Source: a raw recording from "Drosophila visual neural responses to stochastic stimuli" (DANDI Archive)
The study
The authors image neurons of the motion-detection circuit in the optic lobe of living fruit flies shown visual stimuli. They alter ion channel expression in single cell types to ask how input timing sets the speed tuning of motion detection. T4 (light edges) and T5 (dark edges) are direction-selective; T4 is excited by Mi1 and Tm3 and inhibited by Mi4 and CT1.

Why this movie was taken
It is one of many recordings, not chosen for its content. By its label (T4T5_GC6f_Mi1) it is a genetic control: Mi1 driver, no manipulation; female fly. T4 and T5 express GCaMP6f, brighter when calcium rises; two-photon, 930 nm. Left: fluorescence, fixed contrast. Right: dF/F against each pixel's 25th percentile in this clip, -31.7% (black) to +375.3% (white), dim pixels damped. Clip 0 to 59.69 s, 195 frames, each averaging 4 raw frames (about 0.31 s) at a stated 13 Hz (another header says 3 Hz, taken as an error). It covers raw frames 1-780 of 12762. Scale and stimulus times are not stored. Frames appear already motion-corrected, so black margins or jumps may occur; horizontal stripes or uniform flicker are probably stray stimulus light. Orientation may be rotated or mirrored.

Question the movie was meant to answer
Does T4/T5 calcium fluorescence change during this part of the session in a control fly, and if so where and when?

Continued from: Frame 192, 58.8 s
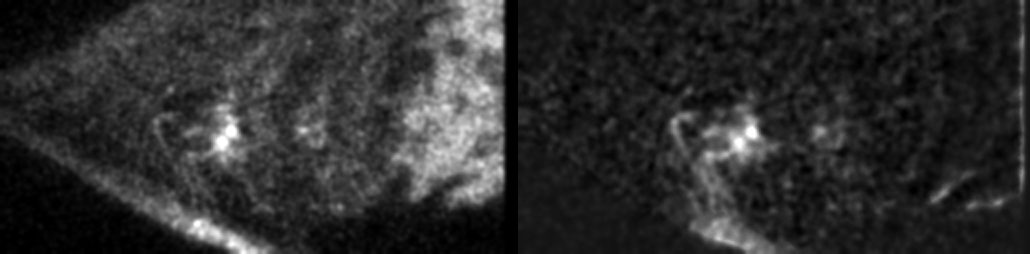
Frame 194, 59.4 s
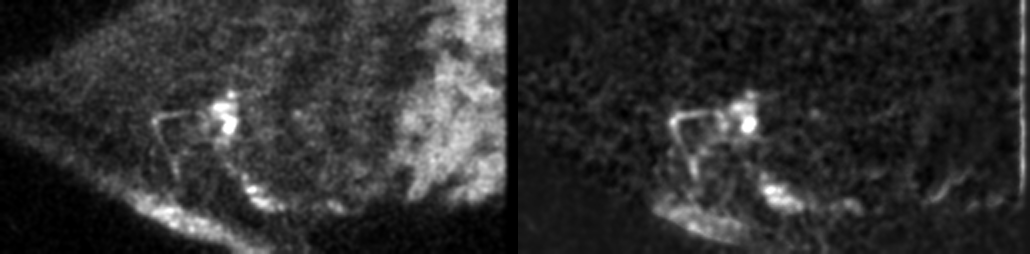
The T4/T5 response hands over to new cells once more, while a second group starts. In the farther patch, the lower of the two intense puncta fades as the upper one strengthens and terminals above it join. The border band's activity shifts toward the wedge's tip, and the earlier neurites dim while the hooked one brightens. Its upper arm now reaches small puncta beside the farther patch, so it probably lagged rather than ending outside this plane. Dendrites, axons and terminals thus advance in step, as an edge crossing neighbouring receptive fields would produce. The column nearer the bright mass sinks almost to noise.

Low in the wedge, a cluster only faint at 59.1 s is intense by 59.4 s, with a weaker tail toward the bright mass. It lies at the base of the farther patch's layer, where the first bout's cluster arose near 11 s, and follows onset by about 1.6–1.9 s rather than 2.8 s. The second bout's low cluster was in the middle layer, so only two of the three bouts share this feature. Its return still favours a second edge over chance firing. Tissue movement cannot explain such opposite local changes. The response is still under way.

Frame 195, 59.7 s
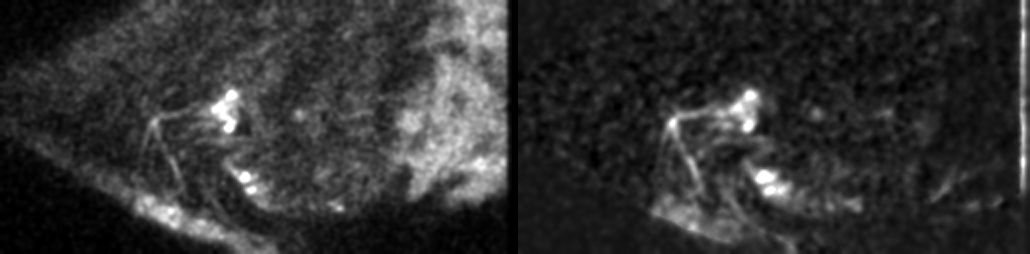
T4/T5 calcium is still being passed along within both active terminal groups as the clip ends. In the farther patch, the topmost punctum, only weak at 59.4 s, becomes one of the brightest, while the strongest lower one shrinks slightly. Activity therefore keeps advancing away from the border band, as expected if an edge is entering the next receptive fields. The low cluster concentrates into its upper puncta while its tail toward the bright mass weakens. This may be the start of upward travel like that near 11–12 s, but one step cannot establish it.

The hooked neurite now runs almost continuously into the farther patch, so it probably supplies that patch itself, not only the small puncta beside it as I suggested. Several other fine neurites, including one curving up from the band's lower end, sharpen together while the bright mass changes outline. A small focus shift probably reveals part of this wiring, but would not explain opposite changes among neighbouring puncta. The band weakens slightly, and recovery falls outside the clip.

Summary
T4 and T5 neurons compare excitation and inhibition from neighbouring points in visual space, then carry direction-selective signals to lobula plate layers; here GCaMP6f reports their calcium. The population was mostly at rest, with three large bouts: 8.3–13.2 s, 32.6–35.4 s (the border band recovering by about 36.6 s), and from 57.5 s until the clip ends. Two small responses came between them: at 22.8–24 s at the bases of two layers, and a weak wave at 45.2–46.8 s in the middle layer.

In each large bout, calcium rose in terminal groups low in the wedge and in the border band, probably dendrites of the same cells. Activity then passed between neighbours: up the farther patch and along the band toward the wedge's tip, with fine neurites lighting between them. The middle layer first climbed, but passed activity downward late in the second bout and again near 46 s. Edges crossing neighbouring receptive fields explain this best. The upper wedge stayed quiet. The bright mass is probably cell bodies, since T4/T5 somata lie in the lobula plate cortex (PMC4496578); one small site in it rose slowly from 12.3 s and recovered by about 26 s.

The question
Yes, T4/T5 calcium fluorescence changes in this control fly, and the movie shows where and when clearly. Terminal patches, neurites and the border band are active in the three large bouts, and terminals alone in the two small ones; 0.0, 20.9 and 43.1 s show rest. Raw fluorescence and dF/F agree, and neighbours change in opposite directions, so movement or stray light cannot be the main cause. Margin lines follow the tissue's sideways shift, and some neurite sharpening may too. The cause is only partly answered. Onsets average about 12 s apart, and three other control flies respond in the same windows (about 8–10, 21–23, 33–35, 46–49 and 57 s), which points to a shared stimulus schedule. Without stimulus times its content and direction are inferred, and unmanipulated flies cannot show what Mi1 timing contributes.

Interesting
1. Layers behave differently. Late low clusters in the first and third bouts lay at the base of the farther patch's layer, about 2.8 and 1.6 s after onset, and at least the first clearly travelled up. The second bout's cluster lay at the base of the middle layer and ended a downward sequence. Since a layer shares one preferred direction, opposite orders in the middle layer may mean oblique edges or overlapping layers. The orders are fairly certain, the meaning is not. Stimulus logs and single edges in each direction would test it.

2. Band, neurites and farther patch are recruited in step, and hooked neurites seem to join them (33.8, 59.7 s). This suggests ordered dendrite-to-terminal wiring. I am moderately confident, since tissue shifts may reveal neurites. Sparse labelling with volumetric imaging, or comparison with the connectome, could trace single cells.

3. One round site in the bright mass doubled its signal over about 4 s and took about 9 s to recover, far slower than any terminal. It could be calcium in one cell body, but a structure drifting through the plane is possible, and it happened once. Volumetric imaging of the cell bodies during repeated stimuli would decide.

